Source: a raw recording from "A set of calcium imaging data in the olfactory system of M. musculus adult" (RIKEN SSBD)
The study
In vivo two-photon GCaMP imaging at several stages of the adult mouse olfactory system, comparing activity during nasal airflow (natural breathing, artificial sniffing or continuous flow) and during odors at several dilutions.

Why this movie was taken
It is one trial of many, not chosen for its content, and may be uneventful. The mouse is tracheotomized, with artificial sniffing at one cycle per 0.6 s (inferred). GCaMP3 reports calcium in olfactory bulb mitral/tufted cells, probably dendrites in glomeruli (inferred). Odor: ethyl hexanoate 1:100 (inferred from the file label) for 12 s; onset is not recorded, but is put at about 55 s from other trials, so offset would be near 67 s. Both panels show the same 322 x 24 µm strip, 0.66 µm per pixel. Top: gray fluorescence, lightly smoothed. Bottom: dF/F against the mean of 48-53 s, blurred by 4 µm: black no change, red +30%, yellow +80%, white +150% or more, blue -25%, cyan -50%. 285 frames, 0.098 s apart, each the mean of 3 scans, cover 48.0 to 75.9 s of an 81 s recording. Motion and bleaching are uncorrected and detector offset is not subtracted.

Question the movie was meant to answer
Does the calcium signal in this strip change around the odor period or with the sniff cycle, and if so where, when and in which direction?

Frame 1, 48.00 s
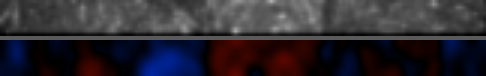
The strip crosses the mouse olfactory bulb, probably its glomerular layer, where mitral and tufted cells send their apical dendrites into rounded tufts of neuropil. Each glomerulus normally collects axons from sensory neurons expressing one odorant receptor. Those axons release glutamate onto the dendrites, while periglomerular and short-axon cells supply inhibition. GCaMP3 reports the resulting dendritic calcium, which follows excitation and spiking with a lag of some hundreds of milliseconds. Because the trachea is opened, air moves through the nose only when the artificial sniff draws it, and airflow itself can drive some sensory neurons, in part mechanically [PMC13116878]. Ethyl hexanoate, expected near 55 s, will test whether these glomeruli are excited, suppressed or unaffected.

At this moment the bulb is in its pre-odor state. A brighter patch about 75 µm wide, bounded by darker gaps, is probably one glomerulus filled with labelled dendrites. Its calcium averages only about 6% above its own baseline mean, while the dendrites in an adjoining zone about 40 µm wide average about 8% below theirs, with the lowest patch near -15%. This opposition could reflect different sniff phases or ongoing activity in separate glomeruli, but one frame cannot separate that from noise or slight tissue movement.

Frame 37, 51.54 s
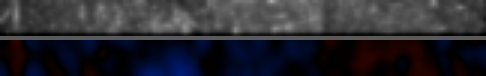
The bulb is still in its pre-odor state, but its calcium already follows the sniff. Dendrites in the probable glomerulus, in the 40 µm zone and in the far zone on the glomerulus's other side rise and fall together about every 0.6 s, with crests near 48.9, 49.5, 50.1, 50.8 and 51.4 s. Averaged over each zone the swings stay within about 12% of baseline, and nothing builds from sniff to sniff. The opposition noted at 48.00 s did not last. Neuropil beyond the 40 µm zone hardly joins the rhythm and only wanders slowly, within about 7%.

In other mice sensory axons and mitral/tufted cells lock to the sniff even without odor [PMC7378796], so each draw of air probably releases a little glutamate onto these dendrites. However, puncta sharpen at each crest, and a bright patch in the 40 µm zone swings most, so slight sniff-timed focus movement could supply part of the rhythm. The neuropil that stays out argues against a change in brightness across the whole field; its receptors may simply be less sensitive to airflow.

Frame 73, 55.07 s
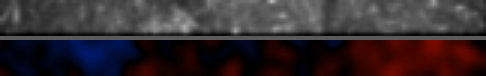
The dendrites keep cycling with the sniff at their pre-odor level, and the far zone's crests grow a little toward the end. Averaged over about 90 µm, they reach +5% near 53.7 s, +11% at 54.29 s and +15% at 54.98 s before falling to +8% now. The probable glomerulus and the 40 µm zone crest at the same times and stay within about 11% of baseline. The neuropil beyond the 40 µm zone slips to about -5% on average near 54.6-55.1 s, no more than its earlier wandering, so it gives no evidence of inhibition.

A slightly stronger puff of airflow-driven glutamate, or the first trace of odor, could enlarge the far zone's crests. That remains a guess, because the last crest is already collapsing on the sniff schedule, odor onset is only estimated, and puncta there sharpen whenever the signal rises. Landmarks hold position, arguing against a large sideways shift, though not a focus change. A response should climb above this rhythm and persist over the following sniffs.

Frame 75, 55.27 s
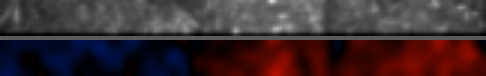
The probable glomerulus and the far zone may be starting to respond. Both fall with the rest of the strip at 55.17 s, as the sniff rhythm predicts, but by 55.27 s the glomerulus averages about +9%, with patches near +17%, and the far zone about +11%. The preceding low was at 54.68 s, so the rhythm alone would leave them near another low at this moment. The 40 µm zone and the neuropil beyond it are indeed still slightly below baseline. An early rise confined to two territories would fit receptor-specific glutamate input just reaching their dendrites.

The rise is no larger than pre-odor crests and rests on one frame, and puncta soften and sharpen across the dip and rebound, so slight focus movement could contribute. The low signal next door is the ordinary trough of the rhythm and does not require inhibition. An odor response remains unproven unless it grows and persists.

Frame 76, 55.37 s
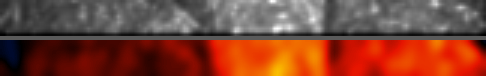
The probable glomerulus is now very likely being excited. In 0.1 s its dendritic calcium climbs from about +9% to +46% on average, far above any pre-odor sniff crest, and nearly the whole glomerulus rises together. The far zone also strengthens, to about +34%, while the narrow gap between them reaches only about +26%. Two territories rising on either side of a quieter border fit sensory axons releasing glutamate onto the dendrites of two glomeruli. The timing matches the estimated odor onset, so a sniff has probably just carried ethyl hexanoate to the receptors, although one airflow-driven burst is not excluded.

The 40 µm zone and the neuropil beyond it rise from just below baseline to about +10-13%. Part of that may be the regular sniff upswing, or out-of-focus light from the bright neighbors, but neither would readily explain the much higher levels within the two zones. Sniff-by-sniff persistence is still untested.

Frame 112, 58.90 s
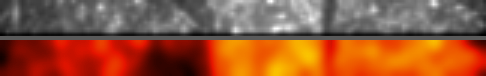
The bulb is now giving a sustained, glomerulus-specific response, very probably to ethyl hexanoate, and it arrives as one calcium pulse per sniff. The probable glomerulus peaks at about +84% at 55.56 s, +120% at 56.15 s and +100% near 56.7 s, then at +85-92%, sinking to about +50-60% between later sniffs. The far zone pulses in step, peaking near +88% and then +80%, with lows easing to about +50%. These swings are several times the pre-odor ones, and sharpness of puncta in the two zones does not follow them, so repeated glutamate input explains them better than focus movement. Receptor adaptation, presynaptic inhibition of the axon terminals or local inhibition probably trims the later pulses.

The neuropil beyond the 40 µm zone behaves differently. It rises about 0.1 s later, peaks near +75% at 55.66 s, sinks to +7% by 56.94 s while its neighbors stay excited, and then returns to about +15-35%. It is probably another glomerulus, with quicker adaptation or stronger early inhibition. The 40 µm zone pulses weakly, between about +10 and +38%; out-of-focus light may contribute, and no suppression is visible.

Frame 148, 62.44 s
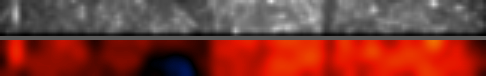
The two strongly driven glomeruli keep pulsing once per sniff, but their response is adapting while odor is probably still present. In the probable glomerulus successive peaks decline from about +93% at 59.10 s to +64% near 62.1 s, and the lows between sniffs from about +53% to +30%. Far-zone peaks ease from about +70% to +60%, and its lows from about +43% to +32%. The pulse height falls little, so much of the loss is in the calcium carried over between sniffs. Sensory-neuron adaptation is a likely cause, since it accounted for reduced glomerular responses after prolonged odor in other mice [PMC4585128]; presynaptic inhibition, local inhibition or bleaching could add.

The weaker neuropil drops to about +7% at 60.08 s, rebounds to +29% near 60.9 s, falls to +8% at 61.26 s and recovers to +35% at 61.66 s. Its waves last about a second and do not follow each sniff.

The 40 µm zone also cycles, from peaks of about +20-34% to lows near baseline. Only a patch within it dips slightly below baseline, and only at the low of the cycle, so there is no sustained lateral inhibition.

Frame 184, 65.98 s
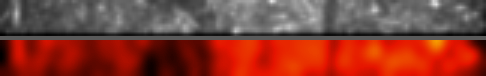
The two strongly driven glomeruli have settled into steady, sniff-locked pulsing. Peaks in the probable glomerulus hold at about +62-70% and lows at about +30-37%, while the far zone cycles between about +30 and +62%, so adaptation has largely leveled off and each sniff still delivers a pulse of glutamate.

The weaker neuropil follows slower, irregular waves. Calcium across its roughly 85 µm width rises from about +18% at 63.03 s to +44% at 63.42 s, falls to +17% at 64.21 s, then stays at about +44-56% from 64.6 to 65.4 s, with only a shallow dip between sniffs, before sinking to +18%. During the lows of its neighbors this surge exceeds them, so a field-wide focus change cannot explain it and the neuropil is not simply weakly driven. It brightens as a unit, supporting its reading as a separate glomerulus. Local excitation by dendritic glutamate or gap junctions, alternating with inhibition, could carry activity across more than one sniff, though its input may also vary.

The 40 µm zone cycles with each sniff between near baseline and about +29%, with no lasting dip.

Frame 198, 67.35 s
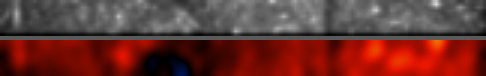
The two strongly driven glomeruli follow two more sniffs, and then the probable glomerulus loses its drive. Its dendritic calcium rises from about +31% to +69% at 66.27 s, falls to +30% at 66.67 s and rebounds to +56% at 66.86 s, with the far zone in step, peaking near +56% and +50%. The 0.6 s rhythm fits a pulse of sensory-axon glutamate per sniff. The 40 µm zone also cycles, between about +26% and +5%, and its puncta soften at the lows, so movement may matter there; in the two driven glomeruli puncta show no such coupling.

The weaker neuropil rises to about +33% with the first pulse, barely answers the second at about +20%, and continues down, again showing separate control.

By 67.35 s the next pulse should be rising, yet the probable glomerulus has slid to about +15%, while the far zone keeps about +26% and the weaker neuropil holds at about +15%. This unequal loss is not simply focus. Odor has probably just ended, though a late pulse remains possible.

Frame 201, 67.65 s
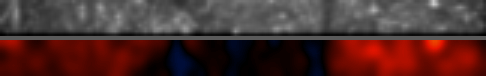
The probable glomerulus has now lost its excitation, while the far zone across the narrow gap still answers one more sniff. The glomerulus's dendritic calcium falls steadily from about +15% to baseline within 0.3 s, and no pulse appears around 67.5 s, when the sniff rhythm would predict one. That strengthens the reading that its sensory axons have stopped delivering effective glutamate input, probably because odor has ended. The gradual fall fits calcium being cleared and GCaMP3 releasing it.

The far zone instead halts its decline at about +27% for 0.2 s, 0.5-0.6 s after its previous crest, before easing to +19%. That shoulder is probably a last, weak sniff pulse: its receptors may still respond to residual odor, or its dendrites may sustain activity longer through local excitation. A field-wide focus change would not readily spare it. The weaker neuropil drifts from about +15% to +11% without another surge, and the 40 µm zone slips from +4% to about +1%.

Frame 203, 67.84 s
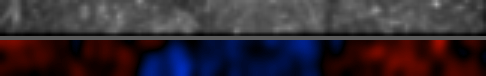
The far zone is now losing its excitation too, so the odor response is fading in both strongly driven glomeruli. Its dendritic calcium drops by about 6 points per 0.1 s, from +19% to +13% and then +7%. Its drive probably outlasted its neighbor's by about a sniff, as glutamate input from the sensory axons waned.

The probable glomerulus slips below baseline, to about -6%, and the 40 µm zone to about -7%, with its lowest patches near -16%. Post-odor inhibition by periglomerular or short-axon cells could do this. However, the weaker neuropil also declines, from +11% to +4%, and the fall is nearly field-wide, at a moment when the sniff rhythm would itself be near its low. The ordinary sniff-timed fluctuation, including any focus movement, probably contributes. Neither undershoot is deeper than the lowest pre-odor troughs, so suppression remains unproven unless it persists through later sniffs.

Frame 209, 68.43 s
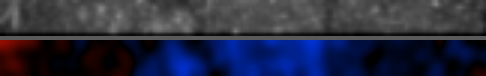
The probable glomerulus is now sinking further below its pre-odor level, so its post-odor undershoot has lasted a full sniff. Calcium across nearly the whole tuft of dendrites slides from about -6% to -13%, mostly after 68.14 s, with no sniff pulse. Its pre-odor troughs reached only about -7%, and those recovered within each cycle, so this is a new, lower level. Local inhibition could cause it, as could sensory axons falling silent after strong drive and removing the input that airflow normally supplies.

The far zone rises once more to about +11% at 68.04 s, one sniff after its shoulder near 67.5 s, probably a last small pulse, then drops to about -4% by 68.43 s. Its opposition to the probable glomerulus means focus alone does not explain the undershoot, although the late decline in both could include some movement.

The 40 µm zone recovers to near baseline by 68.14 s, then falls to about -9%, resembling its usual sniff cycle. The weaker neuropil settles at baseline; tissue at its outermost edge averages about +9%.

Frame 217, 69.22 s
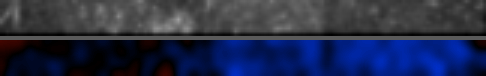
The far zone is now falling below its pre-odor level too, a little over a sniff after the probable glomerulus did. Its dendritic calcium lies between about -2 and -5% until 68.73 s, then sinks steadily across nearly the whole territory to about -14% by 69.12-69.22 s. The probable glomerulus stays near -9 to -13%, with only a faint upswing around 68.8 s that the 40 µm zone shares, so airflow-timed input to it is weak at best.

The two glomeruli that odor drove hardest therefore undershoot in the order they lost excitation. That fits a consequence of prior drive: lingering periglomerular inhibition, after-hyperpolarization of the mitral/tufted cells, or adapted sensory axons no longer supplying airflow-driven input.

The 40 µm zone meanwhile cycles with the sniff, between about -11% and -3%, and the weaker neuropil ends near baseline without another burst, so uniform focus loss or bleaching does not explain the far zone's half-second fall. Puncta keep their positions, but local tilt or drift remains possible.

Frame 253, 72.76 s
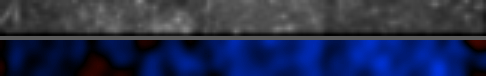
The two glomeruli that odor drove hardest remain below their pre-odor level, and the probable glomerulus is partly recovering. Averaged over each sniff it holds near -12% until about 70.6 s, rises to about -6% near 71.8 s, where one crest nearly touches baseline, then slips back to about -12% at a low. The far zone stays between about -9 and -17% throughout. Both have outlasted any pre-odor dip, so the undershoot passes the persistence test set at 67.84 s.

Both still pulse faintly with the sniff, at roughly half the pre-odor swing. Airflow was probably supplying some of their resting input, and adapted sensory axons or slow presynaptic inhibition would weaken it; GABA-B receptors do restrain these terminals [PMC10733964]. In other mice, suppressed calcium in these dendrites usually accompanies reduced glutamate input [PMC8059884], which favors a loss of drive.

The weaker neuropil stays within about 5% of baseline, so uniform bleaching is an unlikely cause. Puncta in both glomeruli have lost contrast, so local focus drift remains possible. The 40 µm zone keeps its sniff cycle, from about -11% to +6%.

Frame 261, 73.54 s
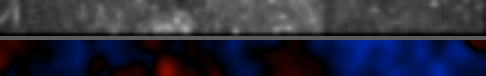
The probable glomerulus again comes close to its pre-odor calcium level, at the crest of a sniff-timed swing. Its dendrites ease from about -12% to -7% at 72.95 s, sink again to -12% at 73.25 s, then rise within 0.3 s to about -1%, with the part closest to the far zone reaching about +5%. A crest near 71.8 s had come almost as high, so this is not the first return. The far zone makes the same two swings, but only between about -14% and -9%, so recovery is unequal. If sensory axons are recovering from adaptation or presynaptic inhibition, airflow could again release enough glutamate to lift one glomerulus.

The 40 µm zone dips and rises on the same schedule, ending with a small patch near +17%, and puncta soften at 73.25 s and sharpen afterward. Sniff-linked focus movement therefore probably contributes to the upswing. Later sniffs must show whether recovery lasts. The weaker neuropil stays about 3% below baseline and shows no burst.

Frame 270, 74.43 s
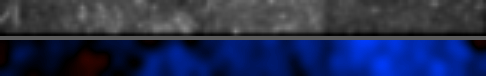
The probable glomerulus keeps cycling with the sniff around a level that has only partly recovered. Its dendritic signal falls to about -9% by 73.84 s, returns to baseline at 74.13 s, with the part near the far zone again slightly raised, then sinks to about -9% by 74.43 s. The last two crests lie 0.59 s apart, close to one sniff, and the average over a sniff is about -5%, against -12% in the first seconds of undershoot.

Weak airflow-driven glutamate input could produce such pulses, but movement is a rival: a patch in the 40 µm zone brightens at the same moments, and puncta soften at the lows. The weaker neuropil changes by only about 4%, if anything slightly in the opposite sense, which a small tilt of the tissue could explain.

The far zone swings in step, between about -9 and -17%, and never reaches baseline. Its depression, now more than five seconds long, still fits adapted sensory axons or slow presynaptic inhibition, though focus drift could deepen it.

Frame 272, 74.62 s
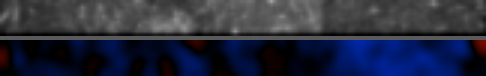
The probable glomerulus is rising again on the sniff schedule, together with the other cycling zones. Its dendritic signal climbs from about -9% to -2% over 0.2 s, with its middle near the mean. The rise follows the 74.43 s low, itself one sniff after those near 73.25 and 73.84 s, so the rhythm simply continues.

The far zone gains just as much, from about -17% to -10%, but from a lower level, so it remains the more depressed of the two. Its slower recovery still fits adapted sensory axons or lasting presynaptic inhibition.

Weak airflow-driven glutamate release could lift both glomeruli at once. Yet the 40 µm zone also rises, from about -9% to -3%, and puncta change sharpness locally, while the weaker neuropil slips by only about 2%. Sniff-timed tissue movement therefore remains a plausible contributor, and a purely neural pulse is unproven.

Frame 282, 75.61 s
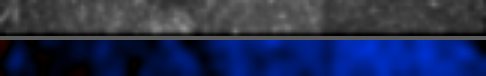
The probable glomerulus is still following the sniff rhythm at or beneath its pre-odor level. Its dendritic signal crests at about +2% at 74.72 s, its highest since the odor response ended, dips to -6% near 75.0-75.1 s, recovers to -2% at 75.21 s, then sinks almost uniformly to about -11% by 75.61 s. The lows again fall about one sniff apart. Recovery is therefore partial and unsteady.

The far zone swings with it, from about -8% at 74.72 s to -15%, up to -11% and down to -16%, but never approaches baseline. More than six seconds of depression after strong odor drive still fit adapted sensory axons or slow presynaptic inhibition, with focus drift unresolved.

Weak airflow-driven glutamate input could drive both, but the 40 µm zone swings with them too, reaching about +5% at 75.31 s, and puncta soften at the final low, so tissue movement remains a rival. The weaker neuropil stays within about 4% of baseline.

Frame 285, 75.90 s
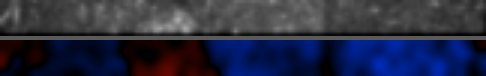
All three cycling zones turn upward again at the end of the movie, the 40 µm zone most strongly. Its signal climbs over 0.3 s from about -6% to +5% across most of its width, about 0.6 s after its crest at 75.31 s. The probable glomerulus rises from about -11% to -8% and the far zone from -16% to -12%, so the two glomeruli that odor drove hardest keep the beat but pulse more weakly and end still depressed.

Airflow-driven glutamate reaching separate dendrites could do this, but puncta brighten in place here as in earlier swings, and local focus movement remains possible.

Overall, odor very probably excited both glomeruli with one pulse per sniff, with adaptation and then more than six seconds of undershoot from which the probable glomerulus only partly recovered. Adapted sensory axons or slow presynaptic inhibition remain the likeliest neural causes, though focus drift is unresolved. The weaker neuropil shows no burst.

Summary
In the mouse olfactory bulb, sensory axons release glutamate onto mitral/tufted dendrites inside glomeruli, while local interneurons restrain both partners. GCaMP3 reports the resulting dendritic calcium. Before odor (48.0-55.1 s), the probable glomerulus, the far zone and the 40 µm zone rose and fell together every 0.6 s, by about 5-10%. From 55.3 s, the first two were very probably excited by ethyl hexanoate, with one pulse per sniff; zone averages peaked at about +120% and +88% near 56.15 s. By 62-66 s both had adapted to steady pulsing between about +30% and +60-70%. The weaker neuropil, probably a third glomerulus, rose to +75% at 55.66 s, fell to +7% by 56.94 s and then followed irregular waves, the largest about +50% at 64.6-65.4 s. The 40 µm zone kept cycling on a smaller elevation, possibly partly out-of-focus light. Excitation ended first in the probable glomerulus (67.1-67.7 s), then in the far zone after two weak extra pulses (by 68.4 s). Both then undershot, to about -12% and -15%; the glomerulus partly recovered, the far zone hardly. Adapted axons or slow presynaptic inhibition could explain this, with focus drift unresolved.

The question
Yes, calcium changes with both. For the odor period, it rises in both strongly driven territories and, less regularly, in the weaker neuropil. The rise starts at 55.27-55.37 s, lasts about 12 s and collapses at 67.1-68.4 s, matching the estimated odor times. A decrease follows in both strongly driven territories (from 67.8 and 68.5 s to the end). Averaged over each sniff, it clearly exceeds their pre-odor range of about 4% either way, and it is too local for uniform bleaching. For the sniff cycle, the signal follows a 0.60 s rhythm throughout. During odor the pulses, about 35-40 percentage points from low to peak in the probable glomerulus, are very probably neural, because they grow several-fold while puncta there do not sharpen in time with them. The small pre- and post-odor rhythm does track sharpness, so tissue movement may contribute to it. Three repeat trials of this field show the same odor response, rhythm, undershoot and order of offset. Odor and sniff timing were not recorded, and no odor-free trial was compared.

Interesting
1. The weaker neuropil loses its first response within about two sniffs and then waxes and wanes over roughly a second, while its neighbors pulse with every sniff. In repeat trials its waves fall at different times, whereas its neighbors' time courses agree closely (correlations above 0.9). Ongoing network activity, such as local excitation alternating with inhibition, may gate it. I am fairly sure of the pattern, less of the cause. Recording sniff pressure, varying odor dilution and blocking gap junctions or GABA receptors would test it.

2. The two strongly driven territories undershoot in the order they lost excitation, for more than six seconds, and their sniff rhythm shrinks to about half its pre-odor size. This could mean airflow-driven input is lost through receptor adaptation or GABA-B inhibition of the axon terminals. Prolonged odor does reduce later glomerular responses mainly at the periphery in other mice [PMC4585128]. Confidence is moderate, because puncta also lose contrast after odor. Blank trials, a calcium-independent reference dye, stopping airflow, imaging axon terminals and a GABA-B blocker would separate the causes.

3. The far zone outlasts the probable glomerulus at offset, with two weak pulses after its neighbor has gone silent, and crosses baseline about 0.8 s later. The same order appears in three repeats, with lags of about 0.1-0.6 s. Its receptors may bind residual odor more tightly, or local excitation may linger. Trials across dilutions, with terminals and dendrites imaged together, would show where it arises.

